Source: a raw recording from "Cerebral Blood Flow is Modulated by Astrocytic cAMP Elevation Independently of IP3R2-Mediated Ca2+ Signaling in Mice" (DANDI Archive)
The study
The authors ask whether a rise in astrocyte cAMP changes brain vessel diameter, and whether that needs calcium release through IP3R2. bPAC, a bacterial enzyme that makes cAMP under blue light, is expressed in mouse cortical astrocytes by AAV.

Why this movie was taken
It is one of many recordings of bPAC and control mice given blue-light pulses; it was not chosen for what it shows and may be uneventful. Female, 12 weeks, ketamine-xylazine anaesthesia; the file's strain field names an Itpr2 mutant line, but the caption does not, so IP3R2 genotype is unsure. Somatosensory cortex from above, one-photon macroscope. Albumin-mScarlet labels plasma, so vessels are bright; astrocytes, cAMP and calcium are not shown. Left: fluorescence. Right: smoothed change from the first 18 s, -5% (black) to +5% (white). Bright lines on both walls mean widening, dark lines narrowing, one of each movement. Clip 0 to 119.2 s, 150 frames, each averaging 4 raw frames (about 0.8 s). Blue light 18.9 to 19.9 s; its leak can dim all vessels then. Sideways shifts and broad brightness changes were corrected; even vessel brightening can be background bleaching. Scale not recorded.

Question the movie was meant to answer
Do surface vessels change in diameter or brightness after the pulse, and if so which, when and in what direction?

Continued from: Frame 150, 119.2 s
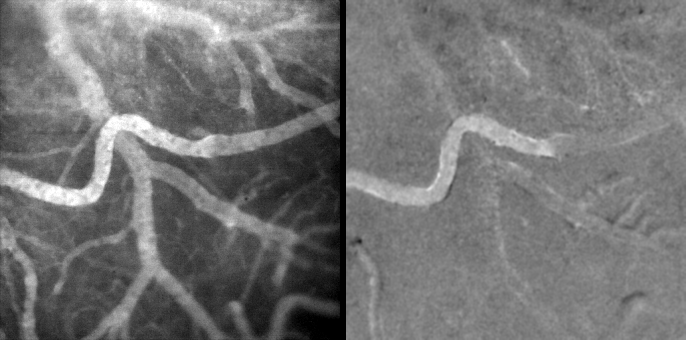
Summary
The pial vessels of somatosensory cortex carry labelled plasma. Arterial muscle sets calibre, veins mostly follow passively, and unseen astrocytes can signal to that muscle. Calibre was steady at baseline, but the probable artery's curved stretch already brightened by about 0.5% at 17.6 to 18.4 s. Blue light (18.9 to 19.9 s) should have raised astrocyte cAMP if bPAC was present. Vessels dimmed together at 19.2 s and recovered by 20.0 s, which fits light leak rather than constriction.

From 26.4 s the curved stretch brightened and never returned to baseline: it averaged about 0.7% to 40 s, 1.3% to 80 s and 2% in the last 20 s, with bouts on top peaking at 50, 54, 66, 74, 88, 91, 98 and 105 s. Bouts reached the field-edge end about 0.9 s after the bulge, and stopped on the bulge's other side. A small edge vessel jumped by over 3% at 32.8 to 33.6 s, from its upper end downward, then faded to about a tenth by the end. Changing red-cell content is my preferred explanation, though red cells were not measured.

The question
The movie answers partly. No surface vessel showed clear widening or narrowing. From about 65 s the venous trunk, and more gradually much of the artery, measured 1 to 2% wider, but this came with sideways shift and is close to the drift in control recordings. A different bPAC recording widened transiently by 3 to 5%, which shows what a response looks like. Brightness did rise, in the edge vessel (32.8 s) and the curved stretch (50.4, 104.8, 119.2 s). The arterial contrast rose about a fifth by the end without matching width, so a deeper lumen is unlikely to explain it alone. A second recording of this mouse, overlapping this field, shows the same edge vessel jumping about 14 s after its pulse, so that event may follow the light; the artery's time course was not reproduced and it fluctuated before the light there too. Without a cAMP readout, certain genotype or a no-light trial, this cannot establish bPAC's effect or IP3R2's role.

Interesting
1. The arterial signal starts at the bulge and travels away at about 15 vessel widths per second. Blood entering there, or a tone change conducted along the wall (about 1.15 mm/s in pial arteries of awake mice, PMC7481125), could do this; the scale is unknown. Such a speed may be slow for arterial blood, so flow may be reduced or the vessel may not be an artery. The order is certain, the cause is not. Line scans of red-cell speed with two-photon depth imaging would separate these.

2. Bouts came about 3 to 14 s apart and grew larger. This could be fluctuating red-cell supply, vasomotion upstream, or undersampled breathing. I am confident in the bouts, not in the mechanism. Faster imaging with ECG and respiration, with and without light, would test it.

3. The edge vessel's jump recurs at the same delay in two recordings of one mouse, and a vessel segment in another bPAC mouse brightened at a similar time; two control recordings showed nothing comparable. Light-evoked redistribution of red cells, perhaps from tone changes upstream, would fit. Confidence is moderate that it is light-linked, low that cAMP causes it. Repeated pulses in bPAC and control mice, with labelled red cells, would decide. A fine vessel beyond the upper bend brightened later (from 92 s) and stayed bright, perhaps a separate local stall.

